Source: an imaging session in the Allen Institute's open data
# When the mouse stops walking, V1 falls by half and a set of LM cells switches on

This mouse was shown the same short visual sequence more than a thousand times, with occasional errors inserted to see whether its cortex would notice. A missing item raised no alarm and a misplaced one only a small ripple. A much larger change came from the animal itself. It walked slowly for most of the session and stopped now and then for three or four seconds. During those stops the primary visual cortex (V1) lost half its activity. In the neighbouring lateromedial area (LM), one cell in ten did the opposite and came alive. The first step afterwards set off a burst in both areas.

The sequence had a surprise of its own. LM cells that had faded under repetition fired at full strength again when a quarter-second change in brightness preceded their grating.

## The circuit and the experiment

V1 receives the retina's signals through the thalamus and is one of the main inputs to LM, which projects back to it. Both areas also receive signals about movement and arousal.

The mouse was a male of nearly four months, head-fixed on a running disc, with no task. It expressed the calcium indicator jGCaMP8s in neurons of all kinds, concentrated in their cell bodies, so excitatory and inhibitory cells are mixed here. Four depths in each area, nominally about 50 to 400 µm, were imaged 9.5 times a second for 74 minutes. They held 940 neurons in V1 and 889 in LM. "Activity" below means calcium events inferred from fluorescence, an imperfect stand-in for spikes that can exaggerate ratios.

For 28 minutes the screen cycled 1,248 times through gratings drifting at 90°, 45°, 0° and 45°, followed by a blank. Each item lasted 0.27 s. In 140 cycles the third item was replaced, 35 times each, by a blank, a 90° grating, another 45° grating, or what I call flicker. Judging by its settings and a brief narrowing of the pupil, this was a patternless change in brightness. Other blocks included gratings shown singly, gratings in a rapid random order, small patches and a movie.

Visual responses were strong, prompt and sparse. Seventy percent of cells were tuned to grating direction, and 79% followed the sequence with a repeatable time course. Yet for any one grating, just 2–8% of cells supplied half the activity. The median cell produced 1.3 large transients a minute, typically a 45% brightening lasting 0.4 s. The busiest tenth of the cells produced 41% of all such transients.

## A pause halves V1

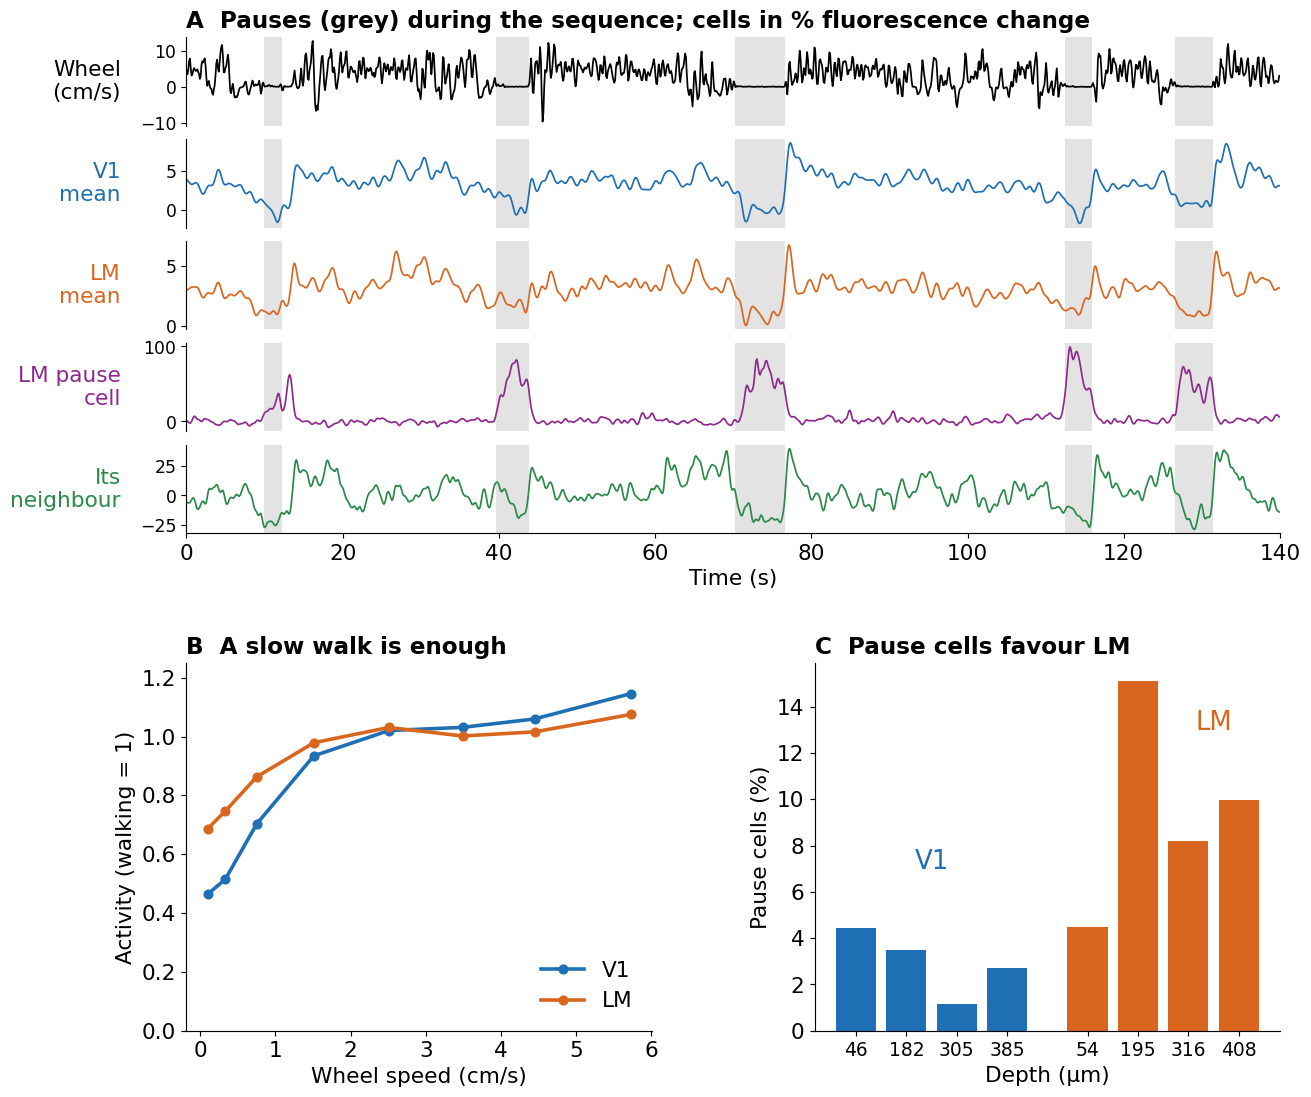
The mouse walked at about 3 cm/s, a crawl by mouse standards. It made 168 pauses of at least two seconds, with a median length of 3.4 s, which filled 15% of the session.

During the sequence, pauses cut V1 activity to 47% of its walking level (95% interval 45–50%) and LM activity to 70% (67–73%). V1 fell in 67 of the 68 pauses in that block. The decline was significant in 69% of V1 cells and 53% of LM cells. In the other blocks the drop was milder, to 59% and 76%.

Very little movement was needed to reverse it. At 1–2 cm/s V1 was already at 93% of its walking level, and the fastest walking raised it only to 115%. Pupil size did not explain the difference: when pauses were compared with walking at the same pupil size, V1 still stood at 44–53%. The message survived the loss of strength. The item on the screen could be read from either area on more than 99% of walking presentations and on 96–97% during pauses.

Some pauses also brought a rhythm, shared by the two areas. Fluctuations at 4–5.5 Hz, near the limit of this imaging, had almost four times their walking power. The rhythm was clear in only 14 of the 68 pauses, however, and was strongest in the first seven minutes of the sequence. Later pauses suppressed V1 about as deeply with little rhythm, so the rhythm is unlikely to be the cause of the drop.

Other work has shown that movement boosts mouse V1. It has also tied a 3–5 Hz rhythm to the loop between thalamus and cortex, and to reduced responsiveness (Einstein and colleagues, 2017; Nestvogel and McCormick, 2022). A plausible mechanism here is that stopping withdraws a steady excitatory support from that loop. This mouse shows how low the threshold can be. Its cortex cared mostly about whether the animal moved at all.

## LM holds cells that wait for the pause

Against this general decline, 94 LM cells (10.6%) and 27 V1 cells (2.9%) at least doubled their activity in pauses during the sequence. In LM these pause cells made up 8–15% of the population at each of the three lower depths. In V1 they made up about 5% at most. They supplied 5% of LM's activity during walking and 24% during pauses. Without them, V1 fell to 45% and LM to about 55%. Without the more weakly rising cells as well, the two areas were similar, at 41% and 47%. Rising cells thus account for most of the difference between the areas in the sequence, and for about half of it in other blocks.

The preference carried over to the blocks that played no part in picking the cells, though it was weaker there. In those blocks 85% of them still favoured pauses, by a median factor of 1.6. Thirty-nine cells doubled their activity in both parts of the session, and 32 of these were in LM. The cell bodies themselves brightened, usually while the surrounding tissue dimmed, so the effect does not come from background light.

The most striking one lay about 410 µm deep in LM. During the sequence it was 20 times more active in pauses than in walking, and across the session it rose in 94% of pauses. Its immediate neighbour, 19 µm away, was its mirror image and lost 95% of its activity when the mouse stopped.

Pause cells were still visual cells. During pauses, 81% of them followed the sequence. The striking cell was also quite capable of firing during walking: the movie drove it about equally in both states, with a ratio of only 1.2. That argues against a simple shift of focus when the mouse stopped. It suggests that walking closes this cell to gratings while leaving it open to other input.

Cells suppressed by running are known to be more common in some higher visual areas than in V1, especially the anterior ones (Christensen and Pillow, 2022). Locomotion also recruits several classes of inhibitory neuron during visual stimulation (Pakan and colleagues, 2016). My guess is that pause cells receive an unusually large share of this inhibition and are released when it lapses. If so, the areas that listen to LM hear from a partly different set of cells when the animal stands still.

## The first step sets off a burst

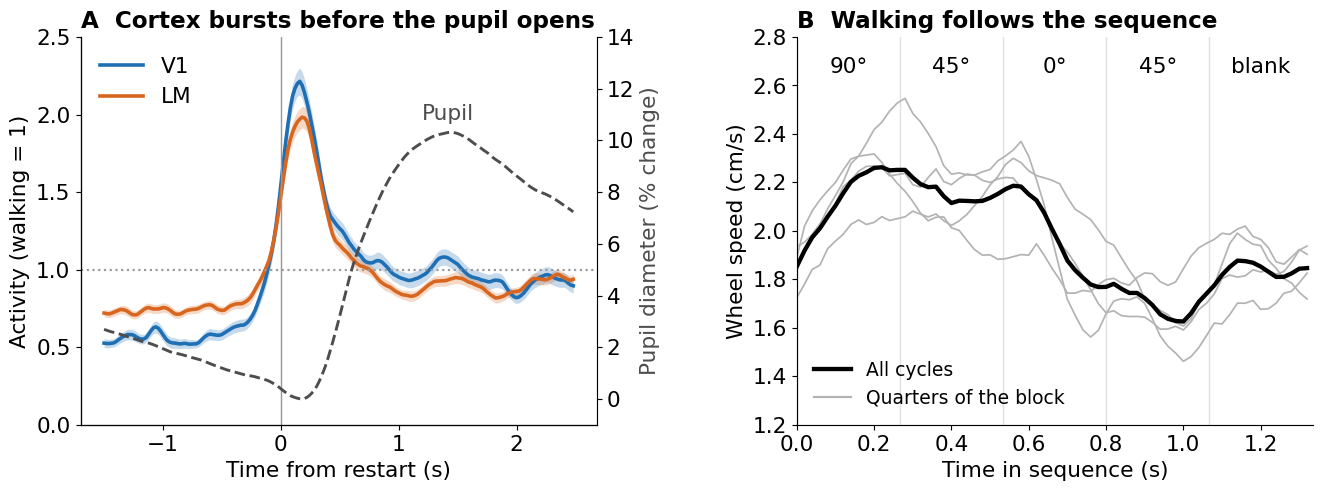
When walking resumed, both areas overshot. V1 reached 2.2 times its walking level and LM 2.0 times, peaking less than 0.2 s after the wheel began to turn. For V1 this was about a fourfold swing within half a second. The burst lasted about 0.4 s and significantly raised 59% of all cells above their walking level, while 6% stayed below it. The pupil was much slower. It began to widen only as the burst peaked, and reached its maximum, 10% wider, at 1.4 s.

An eye movement sweeps the image across the retina and could cause such a burst. Eye movements probably contributed, since the burst grew with their size (rank correlation 0.48). The 49 restarts with a clear jump of the eye drove V1 to 2.7 times its walking level. But 70 restarts with little eye movement still drove it to 1.8, and the stillest 35 to 1.5. Eye jumps in the middle of a walk reached only 1.2, as did ordinary vigorous strides. The large response seems to need the change of state.

One explanation is that movement-related drive returns abruptly to synapses that have rested for a few seconds. Longer pauses did end in larger bursts, but only weakly so (rank correlation 0.22). A jolt of the brain at the first step may add to the signal and cannot be wholly excluded.

## The screen nudges the legs

The influence also ran from the screen to the body. Although the mouse had no control over the stimulus, its speed rose and fell with the 1.33 s cycle. Averaged over all cycles, speed peaked at 2.3 cm/s during the opening 90° grating and fell to 1.6 cm/s during the second 45° grating. A similar pattern appeared in each quarter of the block. The modulation was about four times the size expected by chance (p < 0.001), but it made up only 0.4% of the variance in speed.

A regular beat was not needed. When gratings later came at irregular intervals, speed dipped from an average of 3.6 to 2.8 cm/s about 0.6 s after they appeared (p < 0.001). My guess is that a grating breaking a blank screen briefly checks the stride, and that the sequence repeats this nudge every cycle. The effect is too small to explain the visual responses, which continued during pauses.

## One changed item revives faded LM cells

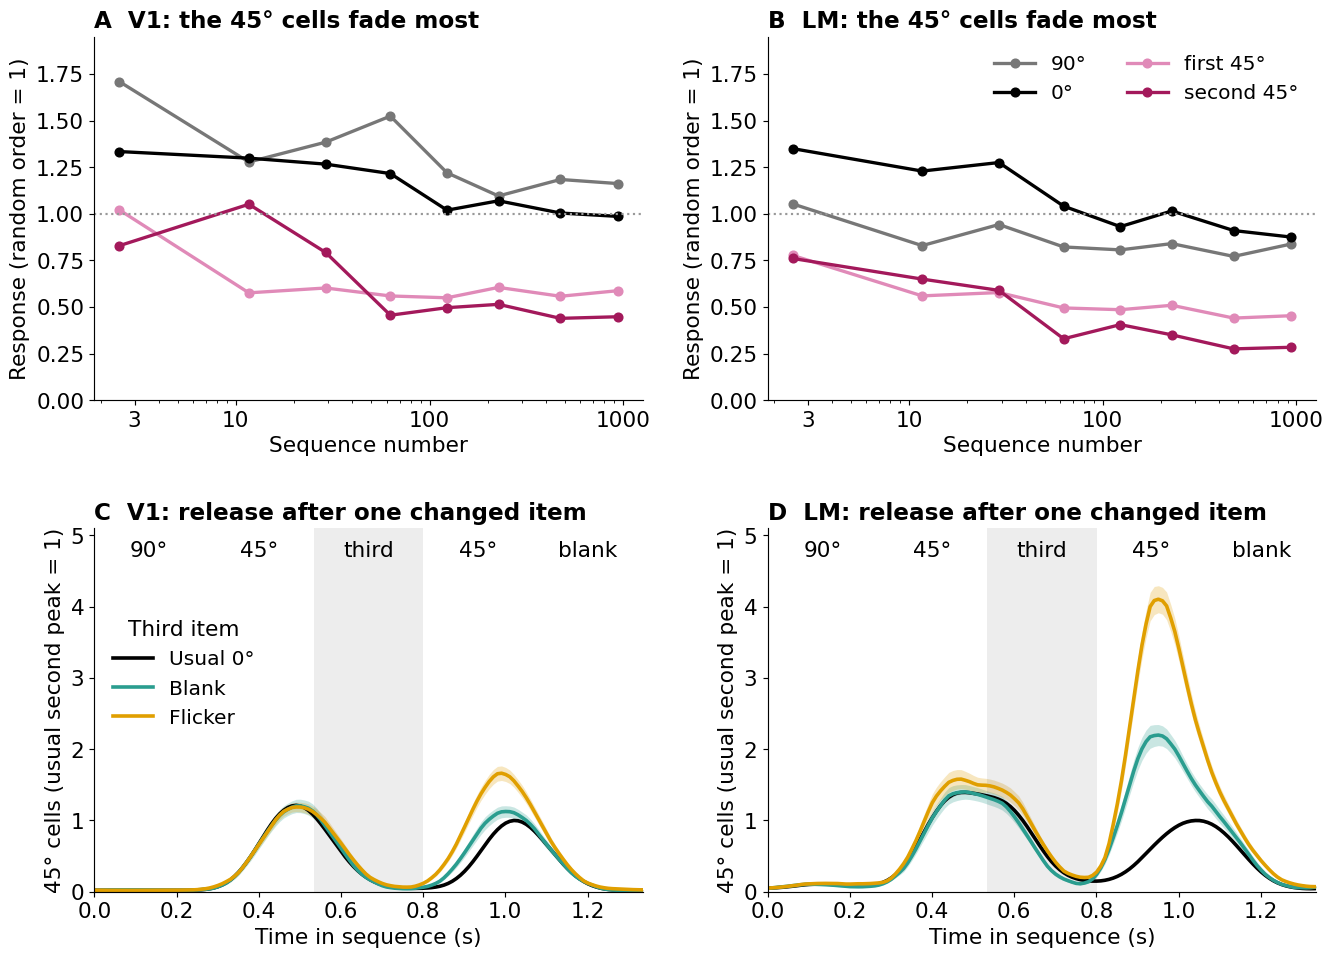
Every item in the sequence was equally predictable, but the cells that preferred them fared differently. Cells preferring 0° or 90° settled at 82–118% of the response they later gave to the same grating in random order. Cells preferring 45°, which came twice per cycle, settled much lower. The 41 such cells in V1 gave 58% of their random-order response to the first 45° and 46% to the second. The 57 in LM gave 46% and 30%. Fluorescence itself shows a milder loss, to roughly 70% in V1 and 50% in LM for the second 45°.

Part of this gap was present within the first few cycles. Against its own level in the opening 18 cycles, the response to the second 45° fell by just over half, while responses to the other three gratings fell by 10–30%. Most of the fading was complete within about 80 cycles, or two minutes. It left no lasting deficit. After the block the 45° cells answered single 45° gratings 1.3–1.4 times more strongly than before it, though the pupil was also wider by then. Adaptation that grows with how often a stimulus appears is well established in V1 (Tring, Dipoppa and Ringach, 2023). It fits this pattern better than suppression of whatever is predictable, although the comparison is between different cells.

The unexpected part was how quickly the loss could be overridden. When a blank replaced the third item, the LM cells' response to the following 45° grating doubled. When flicker replaced it, the response grew 3.5-fold (3.2–3.8) and matched its full random-order strength. Its peak also came about 90 ms earlier. On 30 of 31 walking trials with flicker, the response exceeded the 95th percentile of ordinary trials. The 45° cells of V1 gained much less, 1.2-fold after a blank and 1.7-fold after flicker. In fluorescence the flicker effect was smaller, 2.6-fold in LM and 1.5-fold in V1. By the next cycle it had gone.

Across all cells the areas differed less: the grating after flicker drew 1.7 times its usual activity from V1 and 1.9 times from LM. In LM, though, the 45° cells supplied about 70% of the increase, against a third in V1, and cells preferring 0° or 90° stayed quiet. Not every violation worked: a misplaced 90° grating left the next 45° response close to its faded level. In the random stream, where no direction was overused, a preceding blank gave tuned cells no boost.

The faded cells were therefore not exhausted, since they could still fire at full strength. One plausible mechanism is that each grating recruits inhibition that outlasts it and holds down the weakened response to the next. A patternless interval would let that inhibition lapse. Flicker probably adds drive as well, since the grating then arrives together with a change in brightness. Flicker was itself a potent stimulus for LM, raising total activity 1.8-fold against 1.2-fold in V1. It never appeared outside the sequence, so release cannot be separated from stronger drive.

## Position in the sequence is a trace of the last item

The two 45° gratings in each cycle were identical, yet the cortex distinguished them. About a quarter of the cells preferring 45° responded at least twice as strongly to the first, and only 3–4% at least twice as strongly to the second. From the whole population of either area, the two could be told apart on more than 99% of walking trials.

That might look like a circuit counting its way through the sequence. The substitutions test the idea. Normally the first 45° follows 90° and the second follows 0°. When 90° was put in third place, V1's response to the second 45° resembled its response to the first on all 35 trials, and LM's did so on 27 of 35. A blank or flicker in third place did the same on most trials, so 90° itself was not required. What looked like position was mostly a trace of the previous quarter second. Lingering responses and adaptation would be enough to produce it, and the slow decay of calcium may exaggerate it.

## A missing grating is treated as a blank

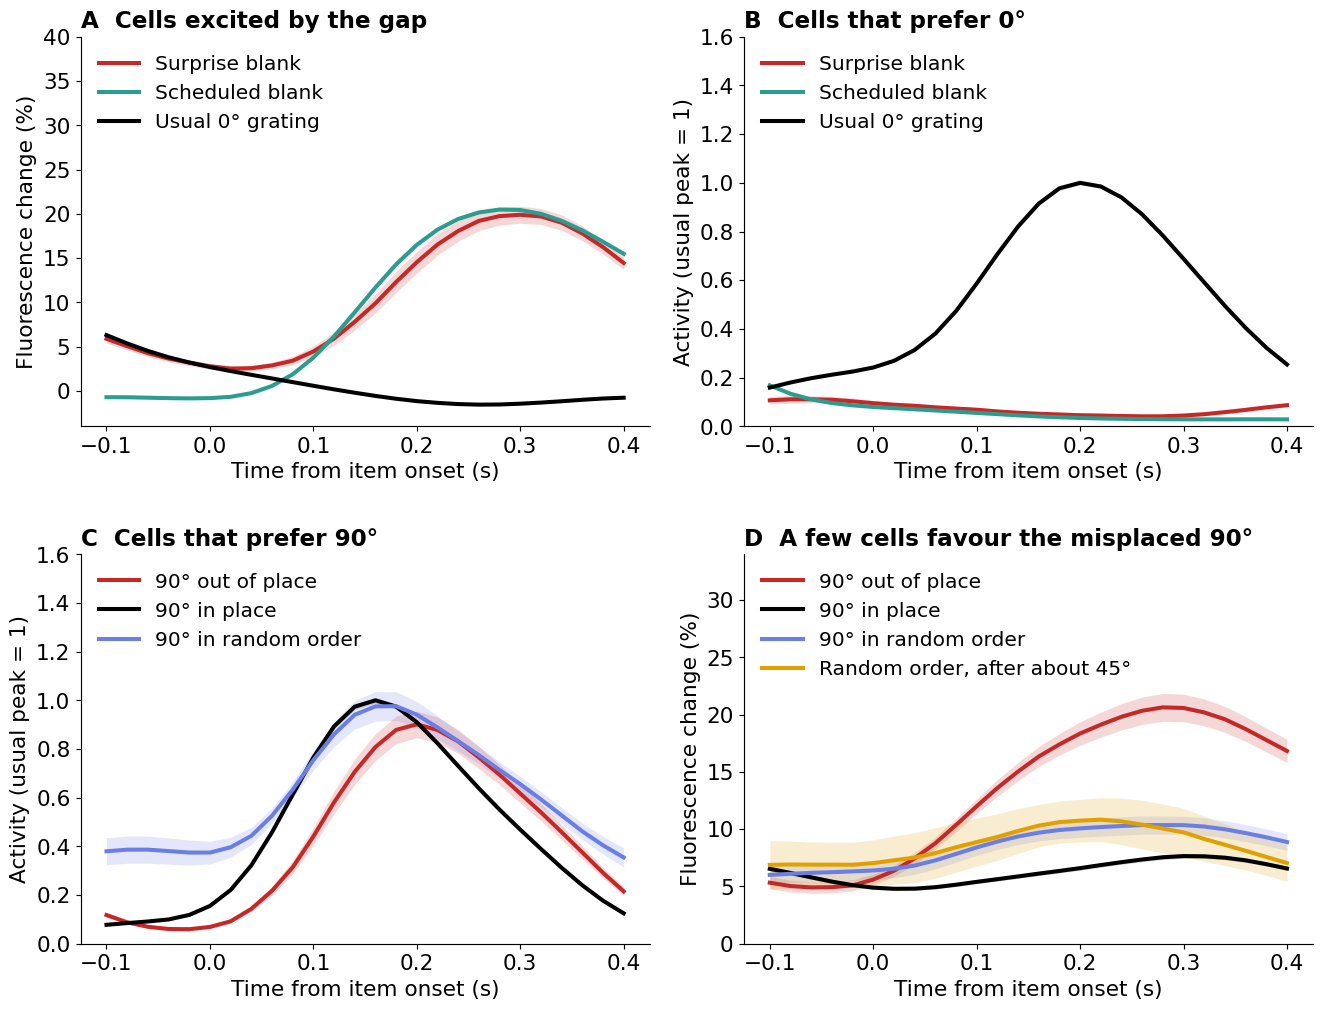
The sequence contains its own control for surprise. The blank that ends each cycle and the blank that occasionally replaces the third item both follow a 45° grating and last equally long. One is certain, and the other occurs in 3% of cycles.

The cortex treated them alike. Total activity during the surprise blank was 1.00 times that during the scheduled blank in V1 (0.86–1.15) and 0.97 times in LM (0.90–1.06). Some cells responded vigorously to the gap and could have passed for error detectors. On fresh trials, however, their response to it was only 1.05 times their response to the scheduled blank (0.90–1.20). Of 92 cells excited by the gap, just 8 significantly preferred the surprising one. Cells tuned to the missing 0° grating did not fill it in. They gave 6–8% of their usual response, against 5–6% in the scheduled blank.

The substituted gratings did raise total activity above that for the usual third item: by 20% in V1 and 25% in LM for 90°, and by about a third for an extra 45°. Neither clearly exceeded the response to the same grating in random order. The main body of 90° cells gave the misplaced grating only 87–94% of their random-order response.

The best evidence for a surprise signal came from 47 cells, 2.6% of the population. They responded more to the misplaced 90° than to the usual item, to 90° in its proper place, or to 90° in random order. Most of them, 70%, were already tuned near that orientation. On fresh trials, cells chosen this way brightened by 19% for the misplaced grating, 7% for 90° in its proper place and 10% in random order. The preceding item did not seem to explain it: on eight random trials when 90° followed a grating near 45°, they still reached only 10%. However, about half as many cells favoured the random-order grating instead, so changes in responsiveness between blocks may contribute.

Other work has found enhanced V1 responses to unexpected orientations after only five to nine predictable gratings (Tang and colleagues, 2023). A preprint reports, after four days of training, extra activity when an image stays on in place of the expected next one, but none for substitutions (Knudstrup, Martinez and Gavornik, 2024). A signal for a missing item may need longer experience than this half hour. How much of the sequence this mouse had seen before is not known from this session.

## What this mouse shows

In these two patches of cortex, the response to a grating depended chiefly on the cell's tuning, on whether the animal was moving, and on what had just been on the screen. V1 was the more dependent on movement, largely because LM had more cells that took over in stillness. Both areas were sensitive to the preceding item, but faded cells rebounded further in LM. These contrasts come from one site per area in one animal, viewing overlapping but different parts of the screen. Whether they hold for V1 and LM in general, and whether inhibition underlies them, remains to be tested.

